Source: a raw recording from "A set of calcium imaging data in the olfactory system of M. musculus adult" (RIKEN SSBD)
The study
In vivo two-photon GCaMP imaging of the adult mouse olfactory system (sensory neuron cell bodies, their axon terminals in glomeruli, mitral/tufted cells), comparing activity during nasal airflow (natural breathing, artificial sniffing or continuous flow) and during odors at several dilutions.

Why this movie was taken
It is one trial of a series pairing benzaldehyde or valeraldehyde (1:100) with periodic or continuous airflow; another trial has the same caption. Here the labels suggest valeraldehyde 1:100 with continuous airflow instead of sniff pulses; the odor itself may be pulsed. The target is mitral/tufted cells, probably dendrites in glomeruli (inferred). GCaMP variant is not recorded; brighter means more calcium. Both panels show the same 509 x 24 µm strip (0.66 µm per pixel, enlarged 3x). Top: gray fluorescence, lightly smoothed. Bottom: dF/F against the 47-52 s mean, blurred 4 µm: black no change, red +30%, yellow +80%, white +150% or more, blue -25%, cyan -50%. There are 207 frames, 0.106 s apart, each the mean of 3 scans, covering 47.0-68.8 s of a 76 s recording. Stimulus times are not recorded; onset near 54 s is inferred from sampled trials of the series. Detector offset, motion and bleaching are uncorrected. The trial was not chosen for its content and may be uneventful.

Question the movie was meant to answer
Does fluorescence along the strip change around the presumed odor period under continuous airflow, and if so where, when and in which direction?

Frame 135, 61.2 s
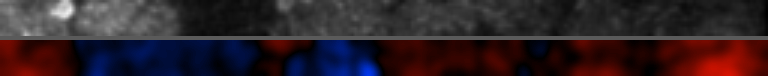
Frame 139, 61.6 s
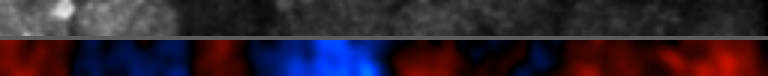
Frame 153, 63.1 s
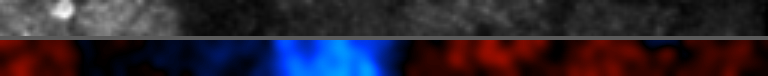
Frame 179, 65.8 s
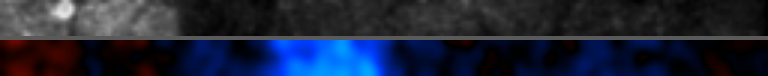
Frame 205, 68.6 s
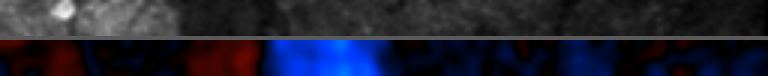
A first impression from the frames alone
The most excited glomerulus stays far below its resting calcium for over 7 s, while its co-activated neighbour does not. Seen: after the last pulse, mitral/tufted calcium crosses baseline at about 61.1 s and reaches about -30% (core -35%) by 63 s. It holds with little flicker to about 66 s and is still about -16% at 68.8 s. Block borders stay fixed. The dim neighbour pulsed at nearly the same size late in the odor period, yet returns only to baseline flicker. Established: odor-evoked suppression of mitral/tufted cells can come from inhibition, afterhyperpolarization or loss of sensory input. Inference: the resting signal here includes ongoing activity, perhaps airflow-driven, that the odor period switches off in this glomerulus only. Receptor-specific desensitization to airflow is attractive but unproven. Uncorrected detector offset means the true fall may be larger.

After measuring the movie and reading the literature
One smell briefly silences a glomerulus's airflow response
After about six seconds of valeraldehyde, one strongly excited glomerulus in the mouse olfactory bulb fell well below its resting calcium in 3 of 3 trials, and in the one trial with puffed air it lost most of its response to the puffs for about four seconds, while five other areas in view kept most of theirs.

Untested first: there is one periodic-airflow trial per odor, probably one animal, and no recording of sensory input or block of inhibition. The cause below is inference.

The first reader's observation holds. After the last odor pulse, the brightest odor-responding glomerulus crosses its resting level at 61.1 s and bottoms near 65 s, at about -35% without offset subtraction and -56% in the gray panel, whose black level is subtracted. Its neighbour returns to baseline. The fall repeats in 3 of 3 valeraldehyde trials and in 0 of 2 continuous benzaldehyde trials, where the same block rises instead. A different block falls in 3 of 3 benzaldehyde trials and in none with valeraldehyde. So undershoot belongs to an odor-glomerulus pair.

Periodic airflow shows what is lost. Before valeraldehyde each artificial sniff drives the target strongly. For about four seconds afterwards its rhythm falls to 14%, then recovers to 68%; 5 of 5 other blocks keep 63-95%. Air was therefore still arriving. After benzaldehyde the target keeps 62%, while two other blocks fall to 4% and 9% and recover. This supports the inference that the resting signal includes airflow-driven activity that odor switches off. 'This glomerulus only' holds for valeraldehyde among six blocks, not for benzaldehyde.

Results against a simple story: one benzaldehyde block that lost its pulses lies above baseline under continuous flow, another loses pulses only late (to 30%), and one block with early decline did not undershoot. Pulse loss and undershoot are thus related but separable.

Mechanism: the undershoot does not follow a block's own calcium load, which argues against simple afterhyperpolarization. Tonic, declining responses in both undershooting pairs suggest adapted sensory neurons, and glutamate imaging elsewhere links mitral/tufted suppression to reduced input. I put loss of input at 50% and lingering inhibition at 30%.

Could processing produce this? Each frame averages 3 scans, still about 5.7 frames per sniff, and the same averaging preserves pulses in other blocks. The excerpt ends at 68.8 s, so full recovery is unseen. The strip is one plane without motion correction, but lateral shift is small and blocks change independently. Black-level subtraction deepens the gray values, and a nonlinear indicator may shrink pulses at low calcium; no target pixel sits at zero, and the neighbour pulses at similar brightness.

The nearest paper opened, PMC13066794, already reports seconds-long post-odor suppression of excited glomeruli. What I did not find in print is the loss and return of airflow responses. The probable source paper is closed to me and may plot these traces. Repeating the periodic trials with sensory-axon calcium or glutamate imaging would decide.

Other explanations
Lingering inhibition in or onto the glomerulus, from interneurons or cortical feedback: about 30%. For: could lower level and pulses in an odor-specific way; favoured in PMC13066794. Against: B2's suppression during valeraldehyde ends almost at once, so that inhibition at least is brief.
Mitral/tufted afterhyperpolarization or threshold adaptation: about 10%. For: follows strong excitation. Against: undershoot does not follow calcium load; GCaMP saturation limits this test.
GCaMP nonlinearity shrinking pulses at low calcium: about 5% as the whole explanation of the pulse loss, likely a contributor. Against: pulses fall relative to local mean too (35% to 15%), and the neighbour pulses at about 20% of its mean at similar brightness. It cannot explain the fall in level.
Residual odor blocking or inversely activating receptors: about 4%; untested.
Motion, focus, bleaching or frame averaging: about 1%.
Airflow stopping: excluded in the periodic trials by other blocks' pulses.

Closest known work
Nearest: PMC13066794 (passages read). Mouse mitral/tufted glomerular calcium, 5 s odors; OFF responses are anticorrelated with ON responses and last for seconds or more. Same: excited glomeruli suppressed after odor, so the undershoot itself is known. Differs: the passages read show no imposed airflow and no sniff-locked measurement after odor. Left as new: loss and recovery of a glomerulus's airflow pulses after an odor.
PMC8059884 (passages read): mitral/tufted suppression often accompanies reduced glutamate; scored only to 0.5 s after odor.
PMC4585128 (passages read): peripheral adaptation of odor, not airflow, responses after 30 s odor.
PMC13116878 (passages read): resting glomerular activity is partly airflow-driven; no post-odor loss in passages read.
PMC5719977 (passages read): mitral cells adapt to continuous odor. 
PMC6397952 (passages read): concentration-change coding; less close.

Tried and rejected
Lateral motion, airflow failure, frame duplication and gray floor clipping: rejected. Own calcium load sets undershoot: not supported. Early decline predicts undershoot: fails for the neighbour in trial 70. My first wording, that benzaldehyde silences one different glomerulus while the neighbours keep their rhythm, was too strong: R1 also loses its pulses and NEIGH loses much of its own later. The dF/F panel pulse amplitude in the target after valeraldehyde (1.5) may be compressed by cyan saturation, so the gray panel is used. Sniff-band amplitude in continuous trials is too small to test. Searches found no direct report of odor-induced airflow-response loss.

